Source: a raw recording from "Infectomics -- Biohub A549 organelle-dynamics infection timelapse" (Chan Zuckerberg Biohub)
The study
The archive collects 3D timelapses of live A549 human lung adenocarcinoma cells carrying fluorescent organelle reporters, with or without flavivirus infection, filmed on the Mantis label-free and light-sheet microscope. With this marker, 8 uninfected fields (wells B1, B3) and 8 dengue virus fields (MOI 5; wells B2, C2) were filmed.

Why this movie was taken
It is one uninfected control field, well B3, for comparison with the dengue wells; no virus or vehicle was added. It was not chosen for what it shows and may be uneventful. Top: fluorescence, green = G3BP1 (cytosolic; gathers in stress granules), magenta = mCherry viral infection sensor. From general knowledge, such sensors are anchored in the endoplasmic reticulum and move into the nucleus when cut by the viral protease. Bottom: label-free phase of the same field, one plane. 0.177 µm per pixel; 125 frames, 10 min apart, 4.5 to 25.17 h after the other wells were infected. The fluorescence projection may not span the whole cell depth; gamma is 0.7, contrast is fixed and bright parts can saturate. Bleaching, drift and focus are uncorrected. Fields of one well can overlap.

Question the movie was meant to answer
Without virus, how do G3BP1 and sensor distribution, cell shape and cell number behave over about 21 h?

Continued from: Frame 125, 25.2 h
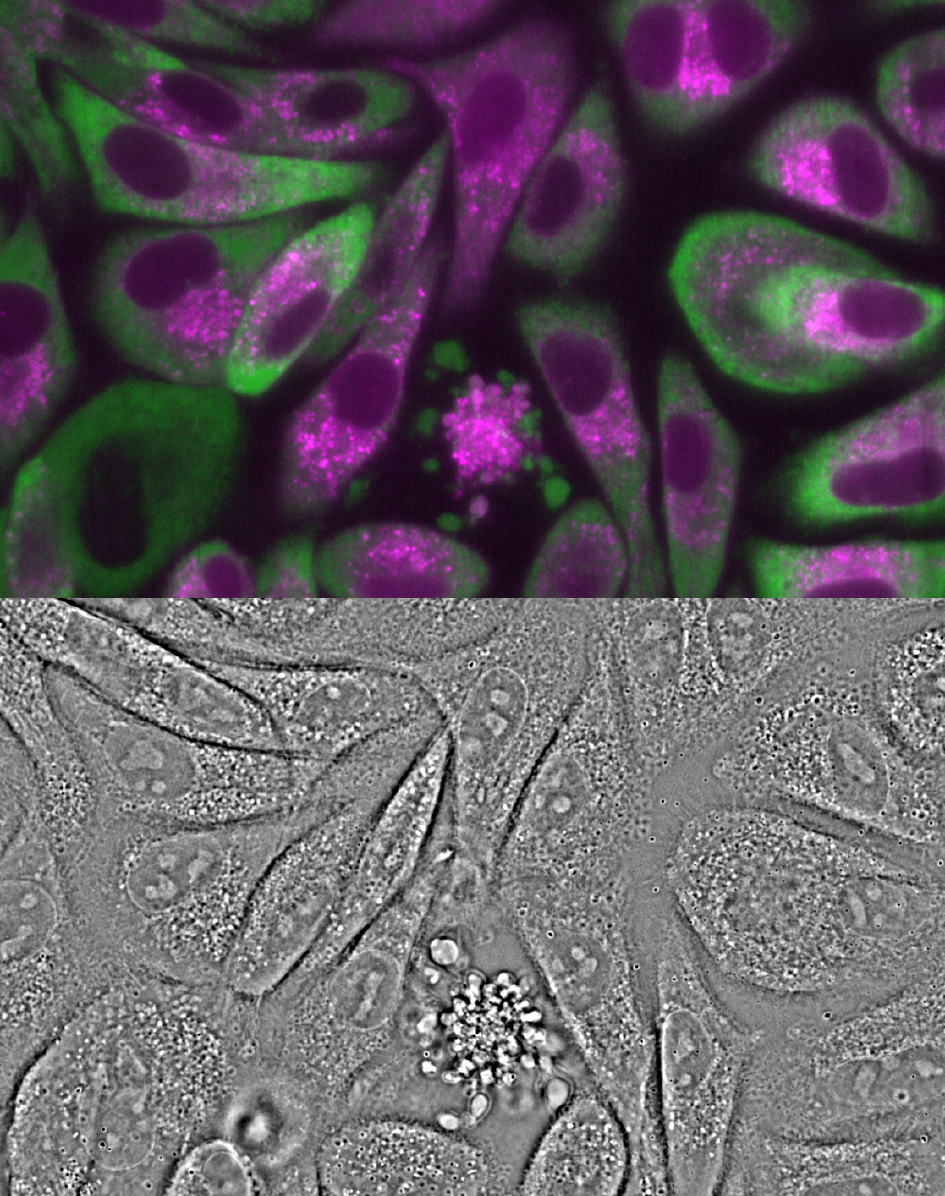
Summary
Uninfected A549 cells keep growing, dividing and migrating for 21 h without visible G3BP1 condensation. G3BP1 stays diffuse and outside interphase nuclei, as expected while translation runs. In mitosis it mixes through the rounded cell, apart from the probable chromosomes, as the nuclear barrier opens (8.8 h, flat left-side cell); daughters exclude it again within minutes to an hour. Well-followed divisions finish near 8.7, 9.2, 9.7, 14.2, 15.3 and 17.7 h. Others are partly seen at the field edges (6.7, 7.7, 8.3 and 10.2 h), and two more right-edge cells probably leave mitosis near 17.5 and 18.5 h. mCherry puncta, probably lysosomal, ring nuclei in interphase and in some cells gather near the spindle poles in mitosis, which would help share them between daughters.

As daughters spread, many cells become crowded and elongated. Two cells probably die by apoptosis: the compact multilobed cell at 10.5 h, whose remnant persists for hours, and the large, flat cell between 24.2 and 24.3 h. Field-wide dimming at 16.8 h reversed by 17.0 h, so it was probably a light-sheet shift rather than stress.

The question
The movie answers this partly. Without virus, living cells show no clear stress granules: at most one strong G3BP1 spot was found in any sampled frame from 4.5 to 24.2 h, against about 60 late in one dengue field. The same search missed faint planted spots, so small or weak granules could escape it. G3BP1 redistributes only with mitosis or death (8.8, 9.3, 17.2, 25.2 h); its field average roughly halves, which bleaching or focus could cause.

The sensor stays largely punctate with a variable, dim nuclear pool from the first frame. Above background, nuclear mCherry in the large, flat cell was about 85% of its starting value at 23.2 h, so no lasting rise appears there, and the corner cell, which seems to lack the sensor, stays near 6% of that. The mCherry background itself drops after 8.2 h and returns at 16.5 h, so raw brightness must not be compared across those times.

Shape shifts toward narrower, more tightly packed cells (4.5 versus 25.2 h). Divisions outnumber the two deaths, so proliferation is clear, but migration across the edges prevents a reliable growth rate, and one field cannot set a population baseline.

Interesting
1. *Possible failed cytokinesis.* The two upper-edge daughters of 7.7 h are parted by a gap until about 9.0 h. It closes by 9.3 h, and by 11.8 h their puncta share one cluster below two nuclei that stay together to the end. Furrow regression or fusion could make binucleate cells. Fairly sure, as overlap remains possible. Test with a membrane marker and tracking at finer time steps.

2. *Nuclear mCherry without virus.* In the lower-edge daughter, nuclear mCherry rises by about 45% from 8.3 to 9.3 h while the nucleus grows from about 34 to 81 square micrometres, then settles back by about 12 h. Soluble sensor or host-cut fragments are probably imported as envelopes reform. Confident of the pattern, unsure of its source. Test with an uncleavable sensor, immunoblots for fragments and a lysosome marker.

3. *Sorted apoptotic disassembly.* At 25.2 h, G3BP1-filled bodies surround an mCherry-rich rosette, suggesting that organelle-poor cytosol separates from organelles. Confident of the separation, less so of apoptosis. Test with caspase and annexin V reporters, organelle markers, and caspase or ROCK inhibitors.

